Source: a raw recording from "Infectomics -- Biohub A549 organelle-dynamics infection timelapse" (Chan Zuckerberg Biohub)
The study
Live A549 human lung adenocarcinoma cells carrying fluorescent reporters were filmed on Mantis, a correlative label-free and light-sheet microscope, under three conditions: uninfected, Dengue virus (MOI 5) and Zika virus (MOI 5). Each condition has 81 fields from one well.

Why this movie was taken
It is one of the Zika fields in a collection made to record cell and organelle dynamics during infection; it was not chosen for what it shows and may be uneventful. Left: fluorescence, green = CAAX-mScarlet (plasma membrane), magenta = H2B-IFP (nucleus). Right: label-free phase of the same field, one plane. No channel reports which cells are infected. There are 11 frames, 120 min apart, from 5 h to 25 h after infection (taking the archive's 'hours post perturbation' as the first frame); 0.260 µm per pixel. Fluorescence is a projection that may not span the cells' whole depth, shown with gamma 0.7 and fixed contrast; the brightest parts can saturate. Bleaching, drift and focus are uncorrected. Fields of one well can overlap, so they are not independent replicates.

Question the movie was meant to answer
Do the shape, membrane, nuclei and number of cells in a Zika-exposed culture change between 5 h and 25 h, and if so how and when?

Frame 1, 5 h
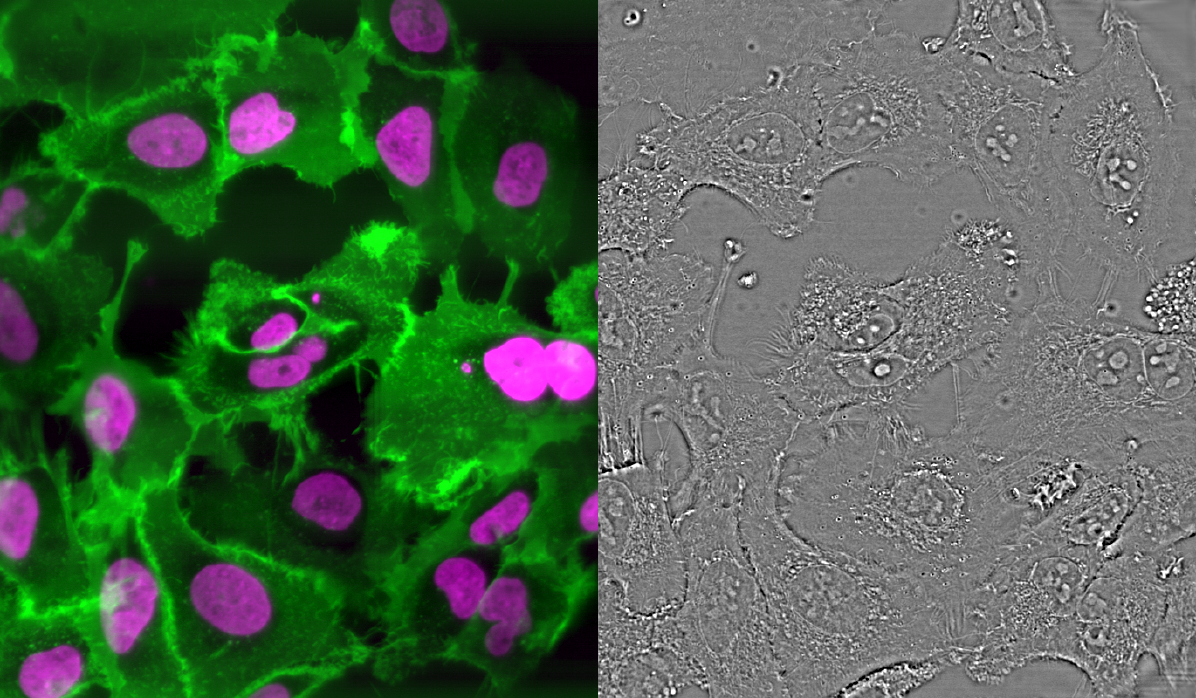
A549 cells are epithelial-derived lung carcinoma cells that spread on the substrate, crawl, divide and press against one another in a loose sheet. CAAX-mScarlet, anchored by its lipid tail, reports the plasma membrane, H2B-IFP reports chromatin, and phase shows nucleoli and cytoplasmic granules. From other work, Zika virus enters by endocytosis, fuses in acidic endosomes and replicates on remodelled ER near the nucleus. Progeny and visible damage usually come many hours later, so the movie asks whether form, nuclei or number change by 25 h. No marker identifies infected cells here.

At 5 h the culture looks adherent and largely intact. Cells are flat, with membrane signal concentrated at contacts, ruffles and thin protrusions bordering open gaps they could move into. Nuclei are mostly smooth, with prominent nucleoli in phase, and none shows condensed mitotic chromosomes. Some irregularity is already present: a very bright pair of nuclei lies side by side, probably in one binucleate cell, with a small H2B body nearby that may be a micronucleus. In the central cluster, membrane curves around one nucleus, suggesting overlapping or partly enclosed cells, beside granule-rich cytoplasm. Such features occur in uninfected carcinoma cultures, so they cannot be assigned to Zika and serve as the baseline.

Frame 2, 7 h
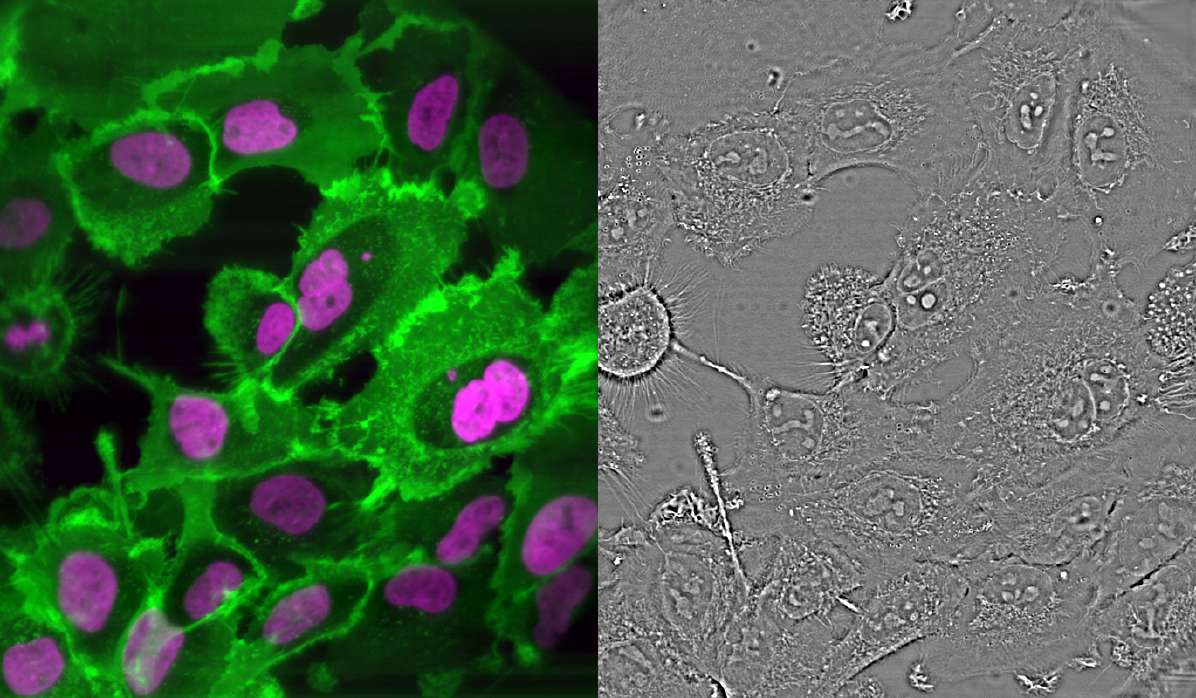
One cell at the edge of the gap has entered mitosis. It has rounded up, its H2B-marked chromatin has condensed into an irregular bar consistent with prometaphase or metaphase, and radial retraction fibres still tie it to the substrate. Known mitotic rounding combines loosened adhesions, cortical tension and osmotic swelling, making room for the spindle. This cell, whether infected or not, can still start division at 7 h; completion is not yet shown.

The central pair has rearranged. The cell with the lobed nucleus and small H2B body now lies beside its smaller, granule-rich neighbour, sharing a straight membrane border, and has spread into the gap. This favours cells sliding over each other, probably by actin-driven crawling, rather than stable engulfment. The bright paired nuclei share one membrane-dim perinuclear zone, strengthening the binucleate reading, and both irregular cells remain well spread. No cell visibly dies, and ordinary migration and division explain these changes without invoking Zika.

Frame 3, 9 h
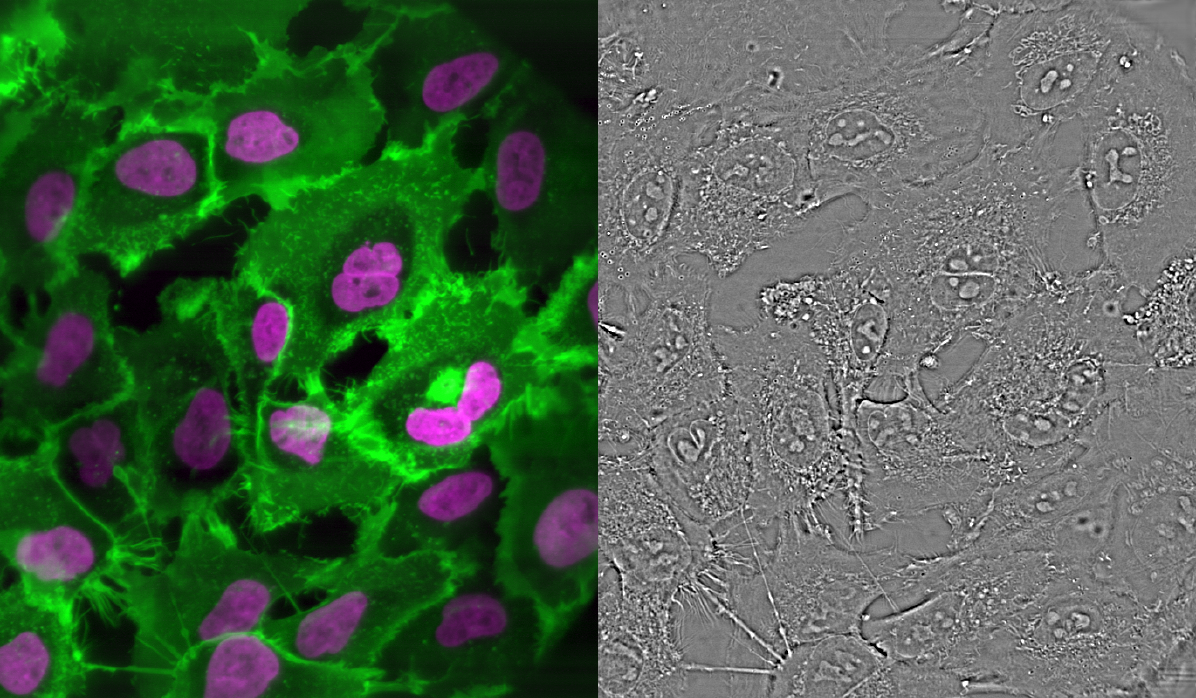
The cells are closing the central gap by crawling and spreading: broad, thin lamellae now cover much of the space that was bare at 7 h. Other edges have drawn back, leaving long retraction fibres anchored to the substrate. The mitotic cell is no longer rounded, and flat interphase cells with dim nuclei occupy its area. Two may be its daughters, but exit from mitosis was not captured and cells moved substantially between frames.

In the binucleate cell, the nuclei have shifted into a V around a new, compact CAAX-mScarlet accumulation. This could be Golgi or recycling membrane gathered near the centrosome, or a fold on the cell surface. Zika is known to remodel ER, but this marker cannot show that. The lobed nucleus keeps a sharp cleft, and its small H2B body now seems to lie against it, implying movement within the cytoplasm. No cell visibly dies, so the culture still looks motile and adherent at 9 h.

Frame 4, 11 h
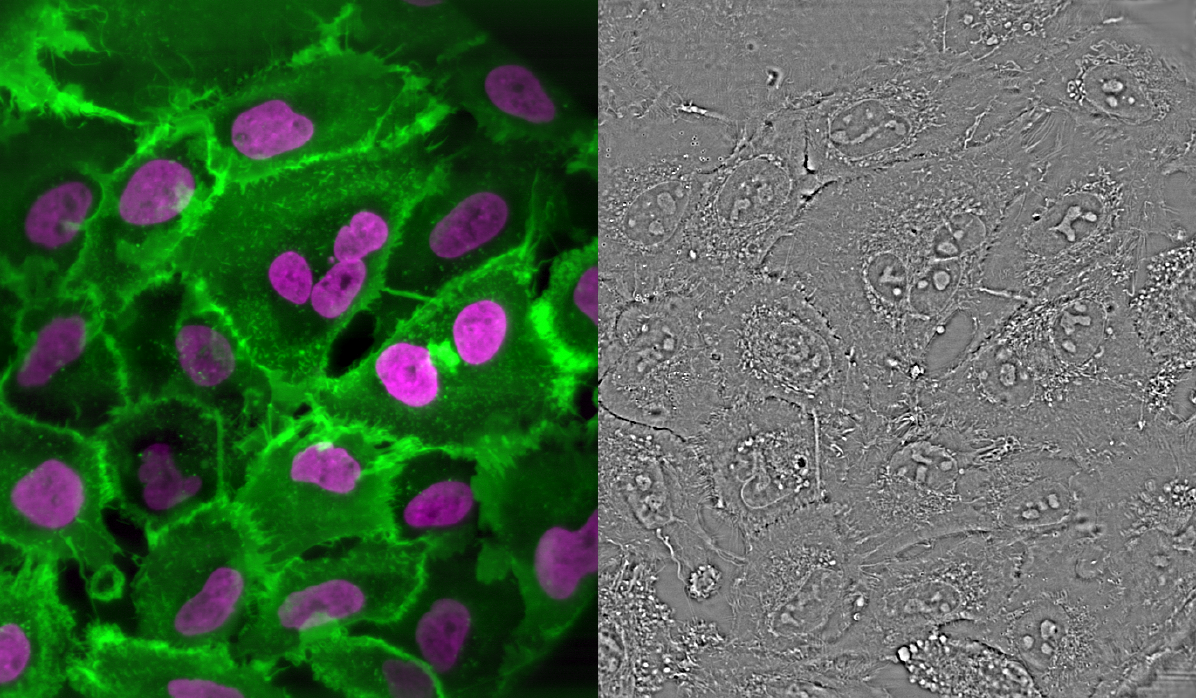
The cell with the lobed nucleus now appears to hold a third nuclear body. Its two H2B lobes have swung apart like a hinge, still touching, and a separate smooth nucleus lies beside them in the same membrane-dim perinuclear zone. Its size and total H2B signal match the small neighbour's nucleus at 7 and 9 h, so it is probably that nucleus, and the CAAX-mScarlet border that curved around it at 9 h is no longer visible. The two cells may have fused, or the large cell may simply overlie its neighbour; a mixed cytoplasm is not demonstrated, and fusion would not in itself implicate Zika.

In another cell, below the field's centre-left, a dim nucleus has become strongly curved, and refractile granules or vesicles crowd the hollow beside it. Organelles gathered near the centrosome can indent a nucleus like this; a viral replication zone is one possible cause, unproven here.

The binucleate cell's nuclei have rounded and separated, with the membrane accumulation persisting between them, which favours a centrosomal Golgi or recycling compartment. Spreading cells have covered most of the remaining gaps. No cell is clearly in mitosis or dying, although one nucleus near the left-centre has lost distinct nucleoli without condensed H2B.

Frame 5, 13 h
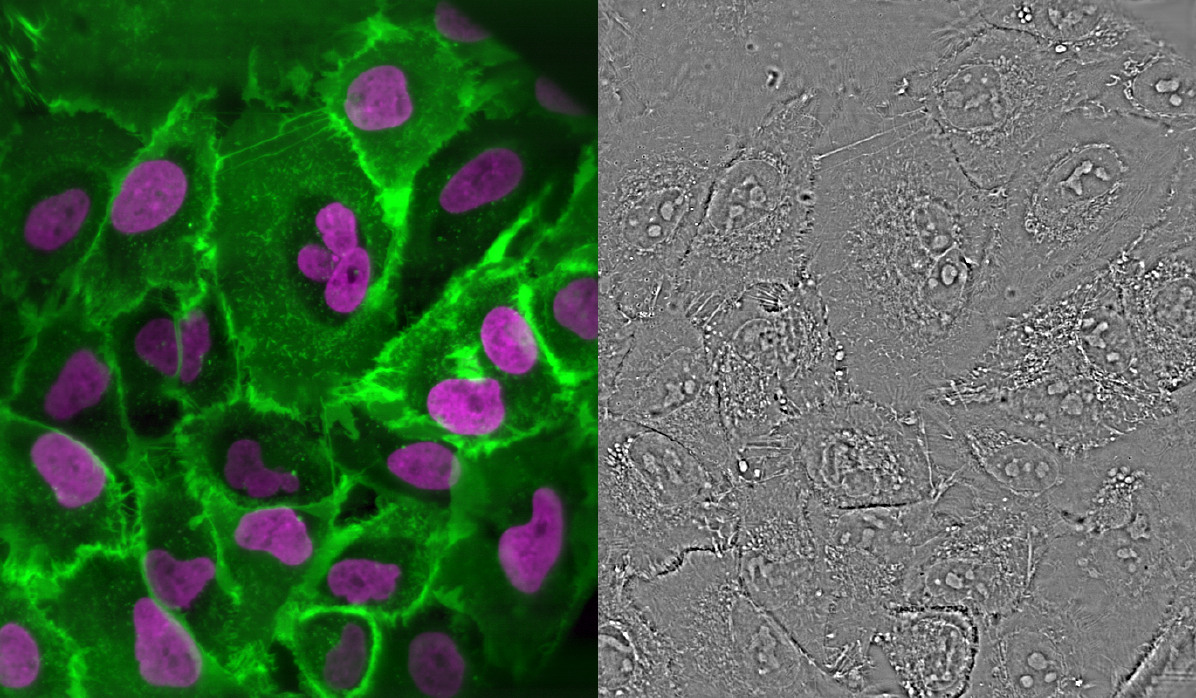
A cell left of the multinucleate one has probably divided since 11 h. Where one nucleus lay, two now press against opposite sides of a straight CAAX-mScarlet border, and their combined H2B signal matches that of the single nucleus within about 10%. Mitosis itself fell between frames, and an overlapping neighbour sliding in is a less likely alternative.

The multinucleate cell now gathers its nuclei like one cell. The two H2B lobes, the third nucleus and the small H2B body have closed into a tight cluster in one membrane-dim zone ringed by granules, with no CAAX-mScarlet border between them. This strengthens the case for a shared cytoplasm over simple overlap, though fusion itself was not seen. Its upper neighbour has crawled away, its rear still tied back by long retraction fibres, and the multinucleate cell's broad lamella has closed the gap beside the binucleate cell.

The binucleate cell has drawn in, with ruffled edges, and its membrane accumulation persists against the lower nucleus. Below, the cell with the dim, curved nucleus still packs granules into the nuclear hollow, so this arrangement has lasted at least two hours. At the bottom, a compact cell has a bright membrane rim but uncondensed chromatin, so it is contracted or hemmed in, not mitotic. No cell visibly dies.

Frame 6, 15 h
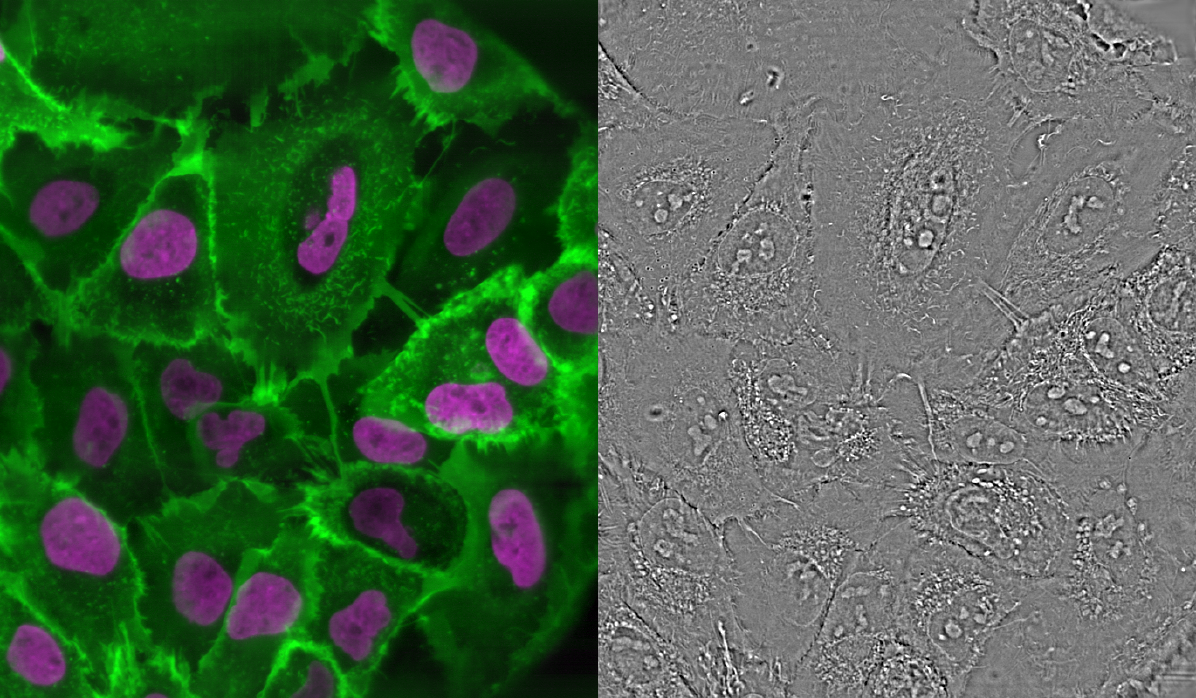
The multinucleate cell appears to be shifting its body toward the ground its upper neighbour vacated. It spreads on that side while its lower edge pulls in, leaving scalloped concave margins and tethers to the cells below and to the binucleate cell, as expected when contraction outpaces release of adhesions. Its two H2B lobes have straightened end to end, but the third body is now only a small, dim patch beside them. It may have slid under or over the lobes, or partly out of the projected depth; this weakens the 13 h reading of a distinct third nucleus, and with it the case for fusion.

Short, curved CAAX-mScarlet threads are more prominent around its nuclei, probably recycling tubules or surface microridges; they do not report viral ER remodelling. The binucleate cell stays compact with both nuclei intact.

Below, the two probable daughters of the 11–13 h division have separated across their membrane border. One has a rounded, dented nucleus, the other a strongly lobed one, from crowding, imperfect nuclear reassembly or internal pressure. The cell with the dim, curved nucleus appears to have crawled about 35 µm to lie beneath the binucleate cell, still carrying granules around its nucleus, so it remains motile. No cell is clearly dividing or dying at 15 h.

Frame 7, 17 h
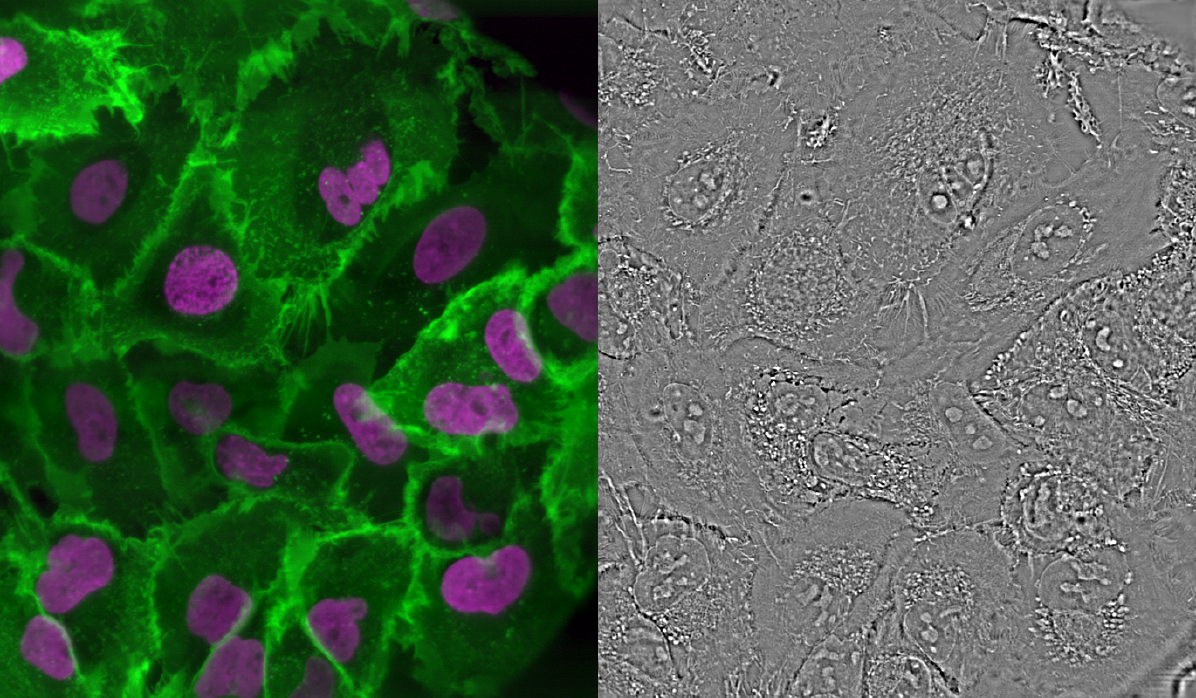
The cell just left of the multinucleate one is probably in prophase. Its nucleus has gone from smooth and oval to round and packed with coarse H2B granules and threads, and its distinct nucleoli have disappeared in phase. In other cells, Cdk1 activation drives condensin loading and nucleolar disassembly at this stage. Apoptotic condensation is less likely because the cell remains spread, without blebs or fragments. Division therefore still begins at 17 h, though this cell's infection status is unknown.

The multinucleate cell has withdrawn its lower edge, leaving a fan of retraction fibres, while a neighbour's thin lamella enters the vacated space. Its nuclei now sit near that withdrawing margin, as in many crawling cells. Three large H2B lobes are distinct again, so the 15 h loss of the third body was probably overlap or depth, although fusion remains unproven.

Below, the multi-lobed nucleus is less lobed but keeps a notched end, and refractile granules now crowd the cytoplasm of both adjacent cells, so crowding alone may not explain its shape. Beneath the binucleate cell, the cell with the dim, curved nucleus has become compact within a nearly complete CAAX-mScarlet rim. A second strongly curved nucleus is entering at the left edge. No cell is clearly dying.

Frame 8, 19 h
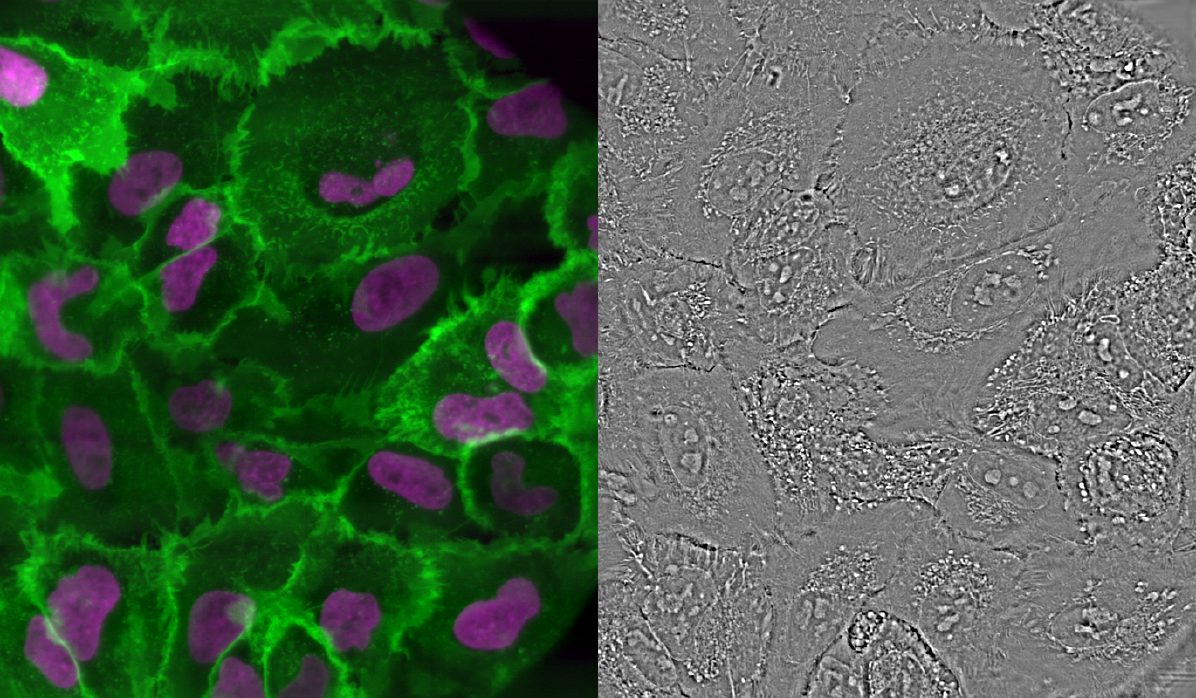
The cell in prophase at 17 h has completed division. Two smaller nuclei now occupy its place on either side of a straight new CAAX-mScarlet border, and phase shows nucleoli returning in both, so mitosis and early G1 reassembly fit within two hours. This confirms prophase over apoptosis. The coarse H2B texture is probably chromatin still decondensing, and the daughters are already flattened against their neighbours. This cell could segregate its chromosomes and divide at this stage, though its infection status is unknown.

The multinucleate cell has released its lower tethers and spread into a broad disc, its CAAX-mScarlet threads encircling the nuclei. Two H2B lobes lie end to end and the third is again only a faint trace, so its identity remains unsettled.

At far left, the cell with the curved nucleus has moved further into view: the nucleus is a horseshoe around a granule-filled hollow. Below the binucleate cell, the compact cell's dim nucleus likewise curves around granular cytoplasm inside a complete membrane rim. Organelles gathering at the centrosome could indent both nuclei, and viral replication membranes collecting there are a possible cause that no marker tests. Neither nucleus has fragmented.

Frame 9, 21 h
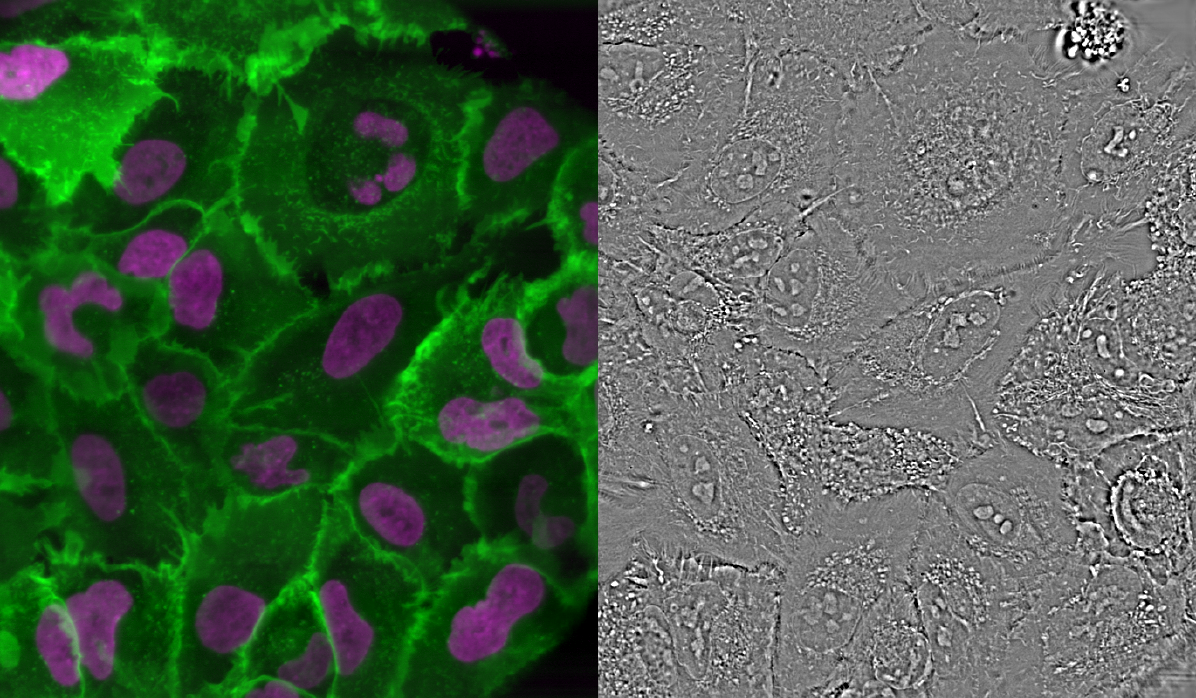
The first clear cell death appears at the upper-right edge. A granular, spread cell there at 19 h has probably become the compact cluster of refractile bodies now seen in phase, with its H2B broken into small, bright specks. This fits apoptosis, in which caspases drive chromatin fragmentation and actomyosin blebbing, although a dead cell drifting in is not excluded. Zika can kill cells, but one death in an unmarked cell also fits normal turnover.

The two daughters have enlarged, smoother nuclei with clear nucleoli, so they have progressed well into interphase. The multinucleate cell shows three H2B lobes and the small body again, arranged in an arc around granule-rich cytoplasm, further evidence that the third lobe's fading was positional.

Several cells now carry a granular zone against the nucleus. In the central cell with the oval nucleus, a finely granular patch is bounded by coarser granules at one side of the nucleus. In the compact cell below the binucleate one, a sharp contour surrounds the curved nucleus together with the granular zone in its hollow, without nuclear fragmentation. In the central granule-packed cell, the nucleus has become more deeply notched. Centrosomal crowding of organelles would explain these shapes; virus-remodelled ER is a plausible content.

